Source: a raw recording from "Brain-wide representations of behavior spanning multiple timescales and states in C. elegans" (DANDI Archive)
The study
The authors image calcium in neurons across the head of freely crawling adult C. elegans while measuring locomotion and feeding, and ask how neurons represent behaviour, over which timescales, and how this depends on the animal's state.

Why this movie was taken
It is one recording of that collection, a young adult (NeuroPAL strain SWF702) behaving spontaneously without stimulus; it was not chosen for what it shows. A stage tracks the head under a spinning-disk confocal. Spots are neuronal nuclei, not identified here. Left: GCaMP (brighter with calcium) as recorded. Top right: GCaMP centred and rotated to hold the head roughly still. Bottom right: calcium-insensitive red nuclear markers, aligned alike; changes shared by both right panels are motion or focus. Each of 100 frames is a maximum projection over depth of one volume, about 0.6 s apart (0 to 59.58 s; volumes 139-238 of 1600), lightly smoothed, at fixed contrast; bleaching is uncorrected. Pixels are 0.36 µm. Overlapping nuclei merge, fast movement smears them, and the view may be mirrored. A separate camera scored reversals (backward crawling) at 14.5-30.1, 32.5-39.1 and 53.6-59.6 s, and pumping at 0 to 0.8 per s.

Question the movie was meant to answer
Does GCaMP brightness of individual nuclei change over the minute, and do any changes not shared by the red channel relate in time to crawling direction or feeding?

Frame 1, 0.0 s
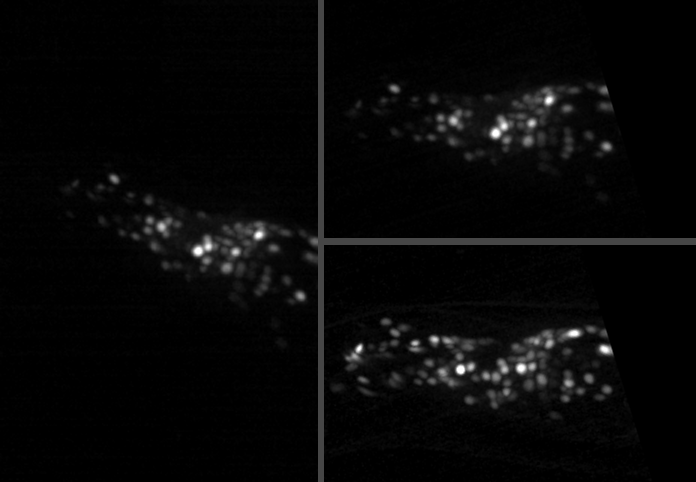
The head nervous system of an adult C. elegans is at work in a freely crawling animal. Its neurons sit in ganglia around the pharynx, the feeding pump, and most send processes into the nerve ring, a neuropil collar where sensory neurons, interneurons and motor neurons connect. From other work, many worm neurons signal with graded potentials, and voltage-gated channels admit calcium as they depolarise, so nuclear GCaMP gives a somewhat slowed readout of activity. Command-like interneurons such as AVA are known to rise during reversals, while others such as AVB and RIB favour forward movement; pharyngeal and serotonergic neurons shape pumping.

The nose tapers to one side and the body leaves the field on the other. A nucleus-poor gap between an anterior cluster and the denser ganglia behind it probably marks the nerve ring. The animal is outside any scored reversal, so it is crawling forward or pausing. GCaMP is uneven: a few nuclei just behind the gap are brightest, while several near the nose are dim despite strong red marker. Those bright cells may hold high calcium, but expression also differs between neurons, so only changes over time, especially around the 14.5 s reversal, can reveal activity.

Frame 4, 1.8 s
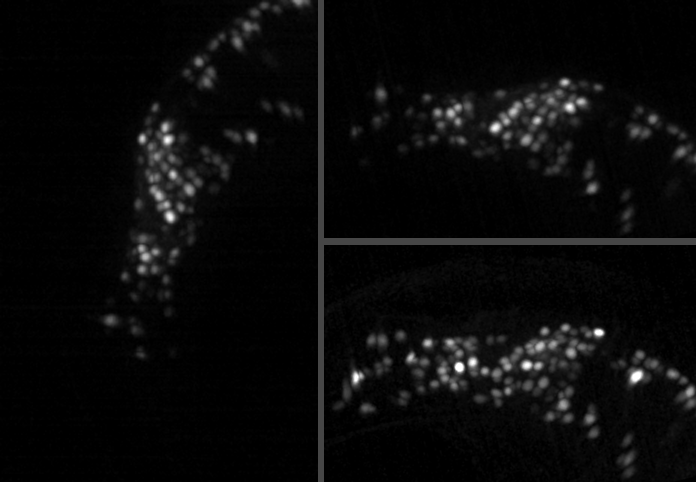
The worm swings its head through a deep turn. Over 1.8 s the head reorients by roughly 100°, faster towards the end, as the body bends sharply behind the ganglia. Body-wall muscles presumably contract along the inner side of that bend and relax along the outer. In other recordings, head motor neurons such as SMD and RMD drive such bends with activity that alternates between dorsal and ventral muscles. Two files of nuclei come into view along opposite sides of the bent body; one probably includes the front of the ventral nerve cord, though dorsal and ventral remain unassigned.

Just behind the presumed nerve ring, several GCaMP nuclei in an oblique row along the outer side brighten progressively, while the brightest cell at the row's front fades slightly. The red nuclei also shift and separate as the head turns, so a calcium rise linked to the turn is plausible but unproven. No reversal is scored here, so this is steering outside backward crawling.

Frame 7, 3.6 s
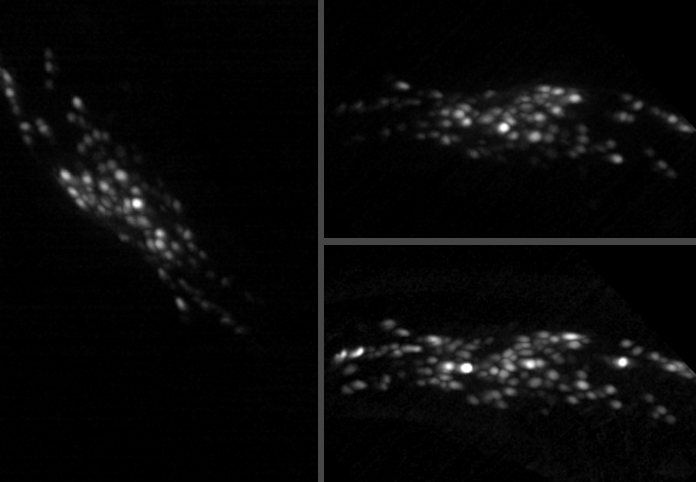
The worm is straightening out of its turn. The head swings about another 55° as the neck bend opens, so the trailing file of nuclei that had hung off steeply now runs almost in line with the head. Either the muscles on the inner side of the bend are relaxing or the bend is passing tailward out of view, as it would in forward crawling. No reversal is scored.

The ganglia also become slimmer, with nuclei drawn out lengthwise and the gap over the presumed nerve ring narrowed. Both channels show this, so it reflects tissue extension, roll or movement smear rather than calcium.

The cell at the front of the oblique row stays brightest and stands out more by 3.0–3.6 s, but its red marker brightens about as much, so its calcium probably holds rather than rises. A nucleus at the row's rear tip is changing: relative to its red marker its GCaMP has fallen by nearly a quarter since 0 s, so this neuron is probably becoming less depolarised. A single bend cannot show whether that follows posture or a slower process.

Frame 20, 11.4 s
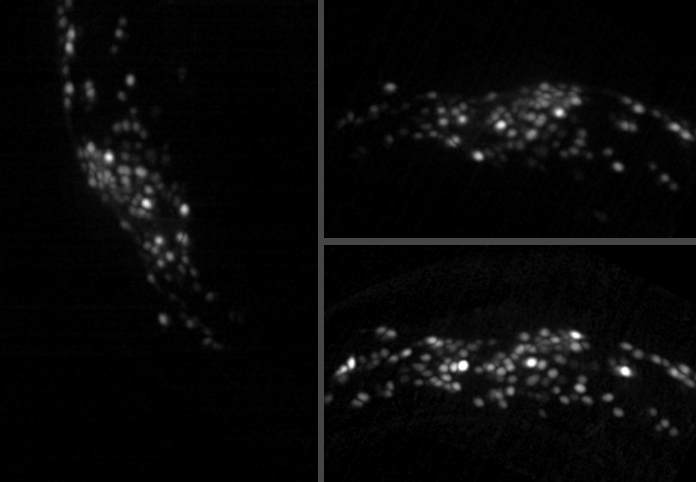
Two neurons raise their calcium several seconds before the scored reversal, while the worm crawls forward and keeps swinging its head. One, near the rear of the oblique row and only weakly labelled by the red marker, is moderate at 3.6 s, stands out by 5.4–6.0 s and stays bright; I call it the rear cell. The other, the edge cell, lies on the opposite edge of the head beside the presumed nerve ring; it is dim at 6.0 s, bright by 7.2 s and still elevated at 11.4 s. Their red markers show no matching lasting rise, so calcium entry through depolarisation is the likelier cause. A strongly marked nucleus at the row's rear tip, the tip cell, does the opposite: its GCaMP keeps fading although its red marker holds.

The head swings strongly between 6.0 and about 7.8 s and returns by 10.2 s. The edge cell's onset coincides with that swing, but both cells stay bright through the return, suggesting a signal slower than one bend. Forward crawling is the simplest correlate; whether they help prepare the reversal is open. The front cell stays bright but also fades, by about a fifth relative to its red marker.

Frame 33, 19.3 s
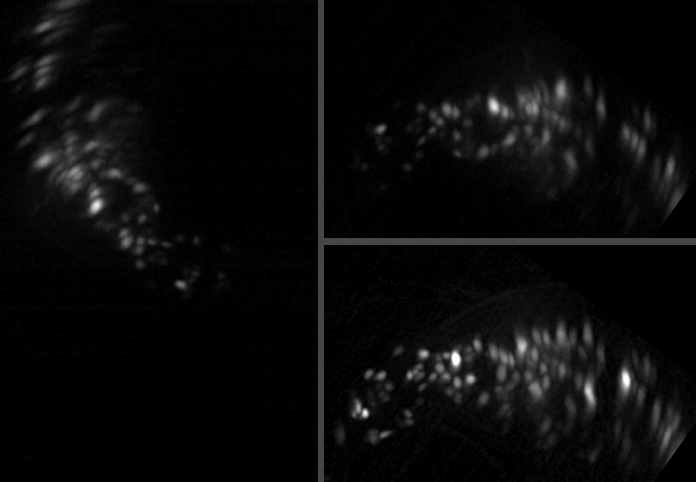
The worm switches into its scored reversal at 14.5 s, and two neurons' calcium falls soon after. The edge cell beside the presumed nerve ring is still prominent at 15.6 s, but relative to its red marker its GCaMP has dropped by about a quarter by then and by about half by 18.1 s. The rear cell falls in step, losing half its GCaMP between 14.4 and 16.9 s while its red marker changes little. Both are probably less depolarised, with calcium cleared over two to four seconds. They rose outside reversal and fall in it, which fits forward-linked activity better than a reversal command, although one transition cannot exclude a link to head posture.

The tip cell does the opposite. Its long fade ends near 15.0 s, and by 18.7 s its GCaMP has gained about two-thirds relative to its red marker, so it is probably depolarising as backward movement begins. The front cell also recovers by about a third, so its level changes with direction too.

The head swings back and forth by roughly 100°, and the neck bend flips again between 18.1 and 19.3 s as the body behind the nerve ring sweeps faster than the nose, smearing posterior nuclei in both channels.

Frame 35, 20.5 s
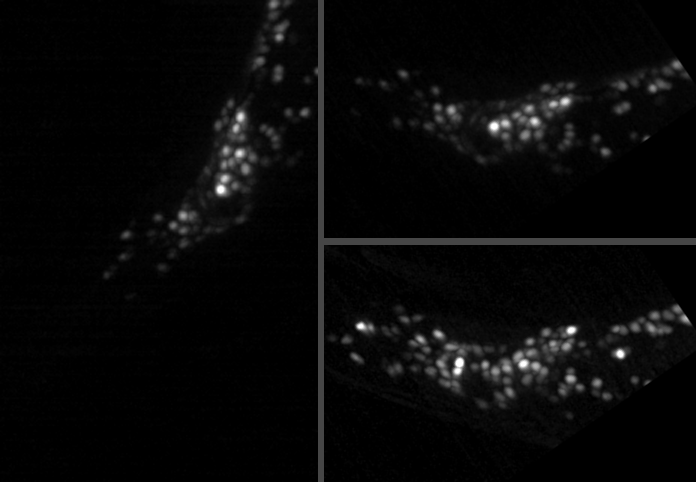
The reversing worm throws its neck into the opposite bend, and the swing is nearly over within about 1.2 s. The ganglia sweep past a steadier nose at 19.9 s, then become sharp by 20.5 s, when the neck is curved the other way and movement has slowed. The scored reversal continues, so contraction has probably passed to the muscles on the other side. In backward crawling, bends are known to travel from tail to head, so this may be a wave reaching the neck rather than independent head steering.

With the ganglia sharp again, the bright nucleus near the row's rear is the tip cell, recognised by its strong red marker, not the rear cell that rose before the reversal. The rear cell's place, further forward in the row, holds only weak GCaMP. The tip cell has gained further on its red marker, so its rise continues through the change of bend and favours a signal tied to backward movement over posture. The front cell and a nucleus midway along the row have brightened too. The edge cell is weak, consistent with low activity during reversal.

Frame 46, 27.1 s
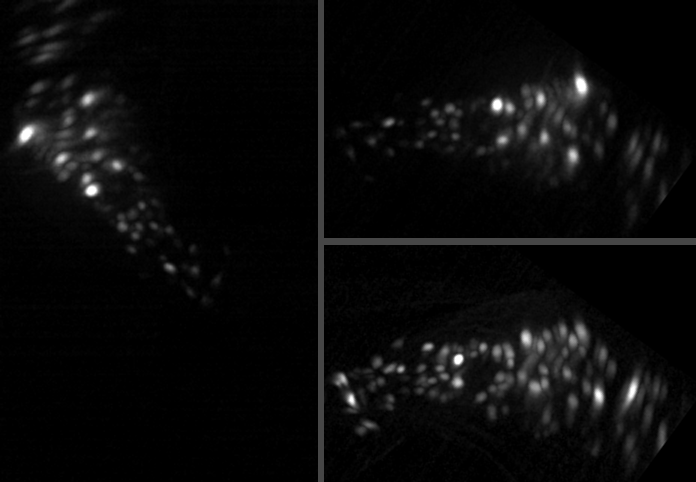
The reversing worm swings its head the other way. The head reorients by well over 100°, mostly between 22.9 and 25.3 s, then recovers part of that turn by 27.1 s, so body-wall muscle contraction has probably alternated between sides as bends passed through the neck.

The tip cell's calcium climbs through this backward run. It is clearly brighter by 22.9 s and rivals or exceeds the front cell at 25.9 and 27.1 s, where it reaches the top of the displayed range. Its red marker shows no matching rise to 25.9 s, and smear should dim it, so sustained depolarisation and calcium entry are likely. The rise outlasts a change of bend, favouring a slow signal. Since this neuron was fading before the reversal and turned upward just after it began, it behaves like one recruited with backward movement. In other recordings the AVA pair rises from reversal onset in this way [PMC8439659], but the cell is not identified here.

The front and mid-row cells also gain on their red markers, so several neurons share the rise. Other posterior nuclei stand out at 27.1 s, but spreading and smear of the ganglia make those changes uncertain.

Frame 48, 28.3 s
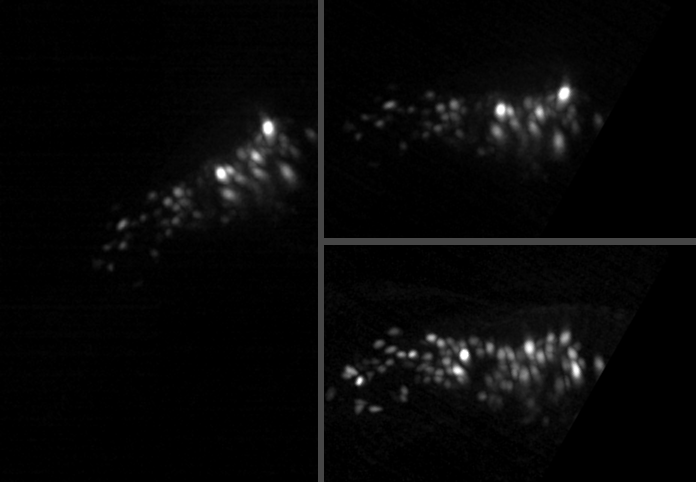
The reversing worm swings its head through roughly another 100° in 1.2 s, at a fairly even rate. The trailing body, sharply angled behind the ganglia at 27.1 and 27.7 s, is nearly in line with the head by 28.3 s as far as it can be seen. Muscles on the inner side of the neck bend are probably relaxing as the next half-wave arrives. This could also be an early part of the reorientation that often ends reversals in other recordings, but the scored reversal continues to 30.1 s.

The tip cell and the row's front cell stay the two brightest neurons throughout. Both sit at the top of the displayed range, so further rises would be hidden, but neither falls. The tip cell's high calcium therefore persists through another large change of posture, supporting a sustained signal over a bend-locked one. The posterior nucleus prominent on the opposite side at 27.1 s remains bright at 27.7 s but weakens by 28.3 s; red nuclei on that side also blur, so a calcium fall cannot be claimed.

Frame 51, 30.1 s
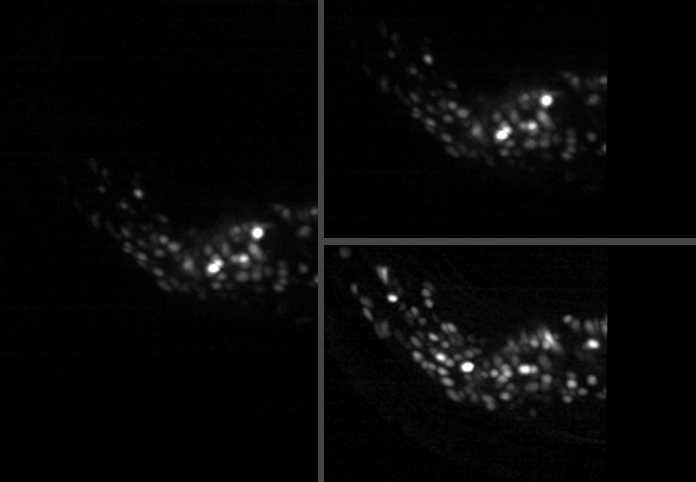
The worm bends its head deeply as its backward run ends. In 1.8 s the anterior head swings by about 80°, slowing towards the end, and by 30.1 s it forms a curve concave on the tip cell's side, centred near the nerve ring. Muscles on that side are probably contracting while the opposite muscles relax. Such bends often reorient worms after reversals in other recordings, and this one begins before the scored end at 30.1 s. Ganglia become sharper and spread out in both channels, as smear eases and more of the body returns to view.

The tip cell remains bright up to the scored end, so this neuron shows no clear shutdown as the deep bend forms; a fall with the return to forward crawling would appear only later. The front cell also stays high. A neighbour just behind it stands out from 28.9 s, but better separation could explain this. The edge cell remains dim, with no recovery yet.

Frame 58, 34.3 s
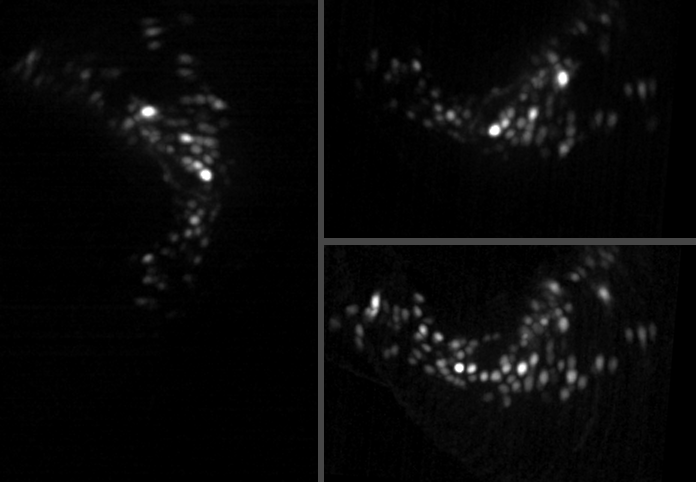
The worm holds its deep bend while switching from backward crawling to a brief non-reversing spell and, at 32.5 s, back again. The curve stays concave on the tip cell's side throughout, so muscles there probably remain contracted. The anterior head first swings on by roughly another 50° in the direction it was already turning, deepening the reorientation, then changes little until 32.5 s. As the new reversal begins, it swings about 150° the other way in 1.8 s, leaving head and neck in a tight C. Nuclei on the convex side fan out in both channels, which reflects bending or roll.

The tip cell stays bright through the 2.4 s break and into the new reversal, and the edge and rear cells do not recover, so none of them tracks each scored switch. The circuit may hold a state longer than one reversal, or calcium may clear too slowly to show so short a break; AVA is known to decay slowly after reversals [PMC8439659]. The front cell also stays high. A nucleus ahead of the nerve ring stands out from 31.3 s and most at 31.9 s, during the break, while its own red marker changes little. A brief calcium rise is plausible, but bright red nuclei alongside make the match uncertain.

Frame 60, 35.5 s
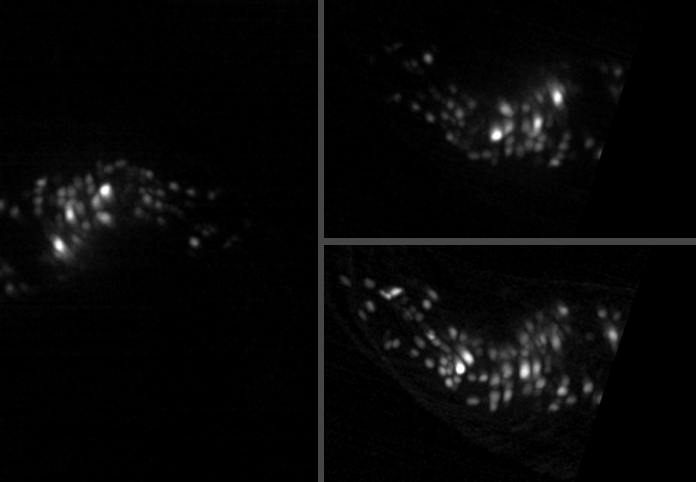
The reversing worm uncurls from its tight C as the head swings about 100° at an even rate over 1.2 s, leaving a shallower bend still concave on the tip cell's side. Muscles on that side are probably relaxing as the bend moves on along the body.

A nucleus beside the front cell, toward the concave edge, is dim at 34.9 s but stands out at 35.5 s. Its red marker brightens in about the same proportion, and red nuclei near the nerve ring change their arrangement, so roll probably brought this cell into clearer view and no calcium entry need be invoked. It is not the edge cell, which lies on the opposite, convex edge and is still dim; low calcium there continues to fit reversal.

The front and tip cells remain the brightest, although movement smears the tip cell, so their calcium again outlasts a large change of posture. A bright nucleus midway along the row also shows no clear change.

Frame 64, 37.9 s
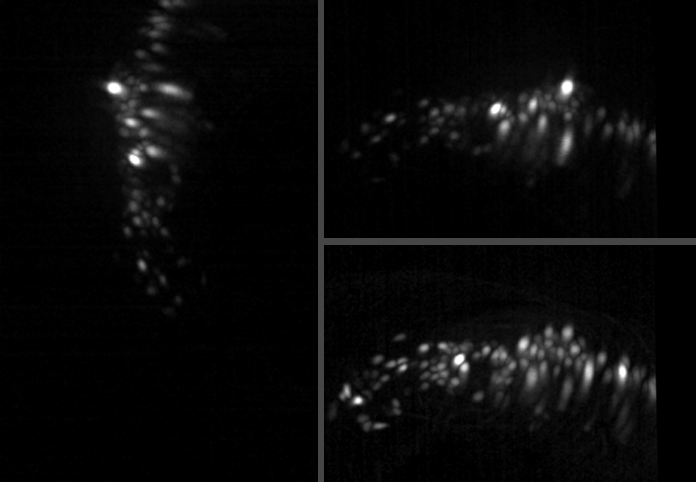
The reversing worm bends its neck to the opposite side, as body-wall muscle contraction has probably passed across the animal with the travelling wave. The bend concave on the tip cell's side opens slowly until head and neck lie nearly straight at 36.7 s. The head then swings about 80–90° by 37.9 s, leaving the tip cell on the convex side.

The tip cell stays bright through this change of sides, at the top of the displayed range by 37.3–37.9 s. Its sustained calcium therefore cannot simply reflect contraction on one side. The front cell also stays high.

The nucleus beside the front cell draws closer as the bend opens, and a similar one appears on its opposite side during the swing. If it is the same cell, roll or movement during the depth scan probably exposed it. Smeared nuclei on the new concave side could likewise be displaced cells from another depth, so no new activation is established there.

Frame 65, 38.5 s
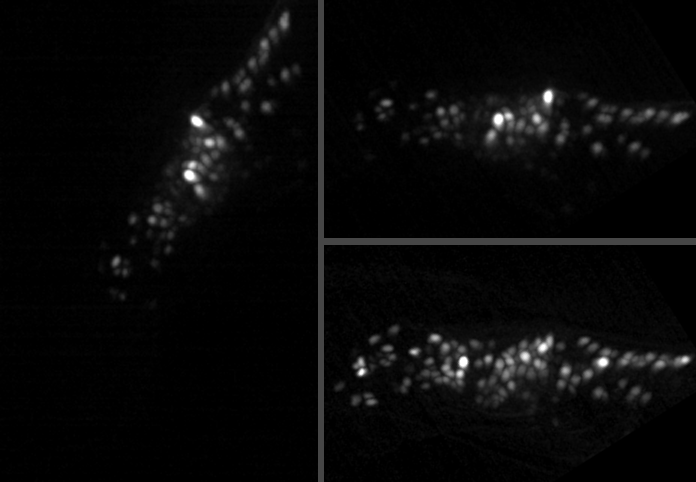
The reversing worm relaxes its newly formed bend, leaving the head and neck almost straight about half a second before the scored end at 39.1 s. The head swings on by roughly 40–45° in one volume, in the same direction as over the previous second, while the ganglia and trunk come into line behind it. Muscles on the side opposite the tip cell have probably relaxed as the wave moves on, and the continuing swing may already lead into a bend toward the tip cell's side.

The streaked nuclei on the opposite side become compact and lose their prominence in both channels, supporting displacement during the depth scan rather than calcium entry. The tip and front neurons remain brightest, so neither shows an early fall before the reversal ends. A neighbour just behind the front cell stands out more, but rearrangement of the red nuclei leaves a calcium rise uncertain.

Behind the ganglia, a nearly continuous file of nuclei runs along the tip cell's side. The dorsal cord is known to lack neuronal cell bodies, so this is probably the ventral cord. If so, the deep bend around 30 s was ventral, as post-reversal turns often are in other recordings.

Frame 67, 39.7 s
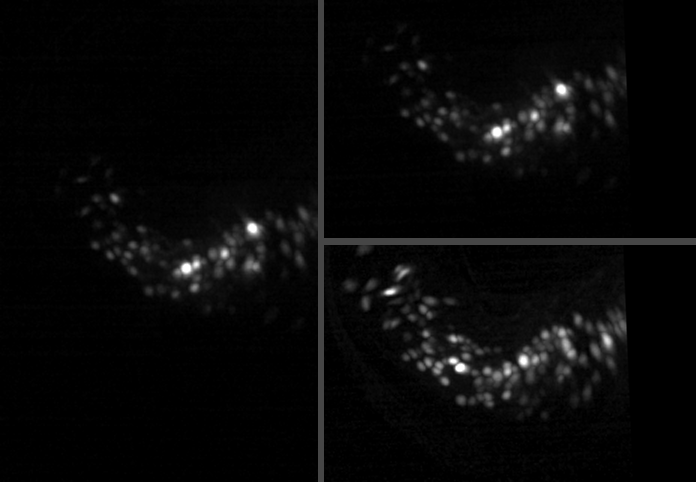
The worm curls into a deep bend as its second reversal ends, so the relaxation seen at 38.5 s was probably the start of a swing to the other side. The anterior head reorients by roughly 100° in 1.2 s, from nearly straight to a curve concave on the tip cell's side. Muscles there are probably contracting while the opposite ones relax. The first reversal also ended in a bend to this side; if the ventral-cord assignment holds, both are ventral. That would suit a post-reversal reorientation, since omega turns are known to start with a steep ventral head bend as forward movement resumes [PMC3614513], but a body wave reaching the neck could look the same this early.

The tip cell stays bright past the scored end at 39.1 s, smeared briefly and compact again by 39.7 s. The front cell and the mid-row nucleus also hold. Only about half a second of non-reversal has passed, too short to judge whether the tip cell's calcium will fall. The edge cell is still dim relative to its red marker, so it has not recovered.

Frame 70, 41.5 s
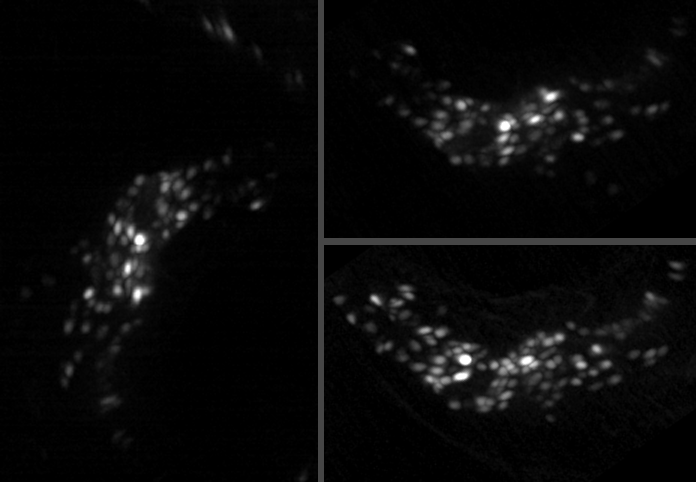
The worm deepens its post-reversal bend into what is probably an omega-like turn. The whole head rotates about 120° in 1.8 s toward the tip cell's side, fastest through 40.9 s. The bend now extends behind the ganglia: the trailing body arcs round in a C by 40.9 s, and at 41.5 s a file of nuclei, probably the worm's own body, lies ahead of the nose. This favours the reorienting turn I had left open at 39.7 s. Sustained contraction on the concave side, spreading tailward, would explain it and would redirect forward crawling.

The tip cell stays bright more than 2 s after the reversal ended. It looks somewhat weaker at 41.5 s, but its red marker weakens too as it is stretched and overlaps a neighbour, so a calcium fall is only a possibility. The front cell holds. The mid-row nucleus stands out more at 40.9 s, but its red marker brightens in proportion, so no calcium rise is shown. Several nuclei between the front cell and the convex edge also gain prominence, but they elongate and rearrange in both channels. The edge cell remains near its red marker's level, so its recovery has not begun clearly.

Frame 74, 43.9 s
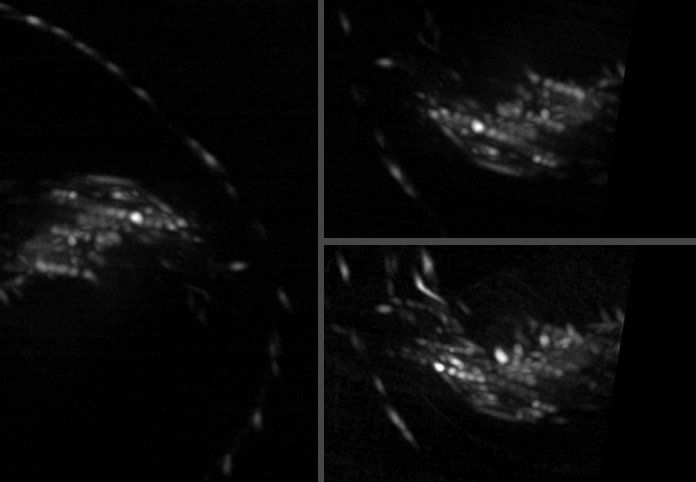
The worm is closing its omega-like turn into a loop. For about 1.8 s it holds the deep bend with little change, concave on the tip cell's side, while a longer stretch of its own body, seen as a single file of nuclei that is probably the ventral cord, comes into view ahead of the nose. Then, by 43.9 s, the head lurches and the nose hooks further toward the concave side, close to that file. Strong contraction on this side probably continues, and the nose may be sliding along its own body, as in typical omega turns [PMC3614513], though contact cannot be seen.

The tip cell is compact and bright at 42.7 and 43.3 s, over 4 s into non-reversal, though just below its level during the reversals. Slow clearance could explain this, since AVA is known to decay slowly after a reversal [PMC8439659]; continued activity during the turn could too. At 43.9 s smear hides it, but the front cell remains bright. The mid-row nucleus fades slightly relative to its red marker. The edge cell edges upward from 42.1 s. The diffuse nuclei behind the mid-row nucleus at 43.3 s appear in both channels, indicating displacement.

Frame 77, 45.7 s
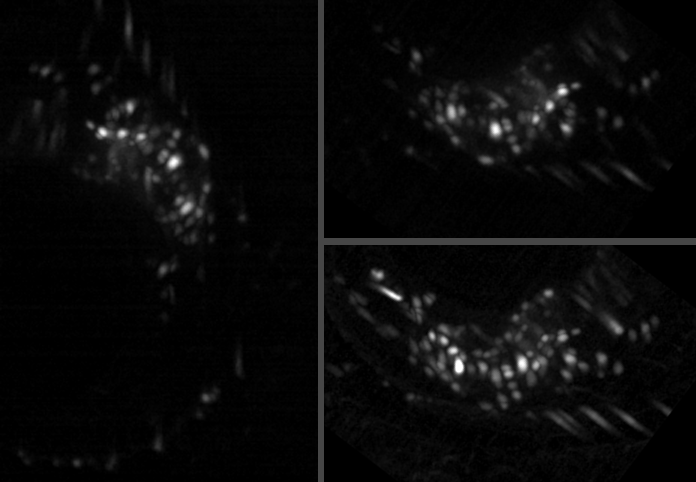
The worm slides further round its omega-like turn. The head rotates another 60° or so toward the tip cell's side, mostly by 44.5 s, and its own body now runs round the convex side and ahead of the nose, so the head is nested inside the loop. Ganglia sharpen as the lurch ends. By 45.7 s the rest of the body streaks while the ganglia blur less, so the trunk is probably sweeping past a steadier head, perhaps as the turn starts to unwind.

Neurons now exchange roles. The tip cell is still bright but lower than before the lurch. Just ahead of it in the row, the weakly red-marked rear cell, dim since early in the first reversal, comes back: it is faint at 43.3 s, clear by 45.1 s and more than three times brighter by 45.7 s, with much less change in its red marker. The edge cell recovers over the same seconds, its GCaMP more than doubling relative to its red marker since 41 s. Both neurons were high before the first reversal, so their joint return favours activity that is suppressed with backward crawling, although the turn itself could drive it. The front cell holds. An anterior nucleus that looks enlarged at 45.7 s does so in red too, so calcium entry is unproven.

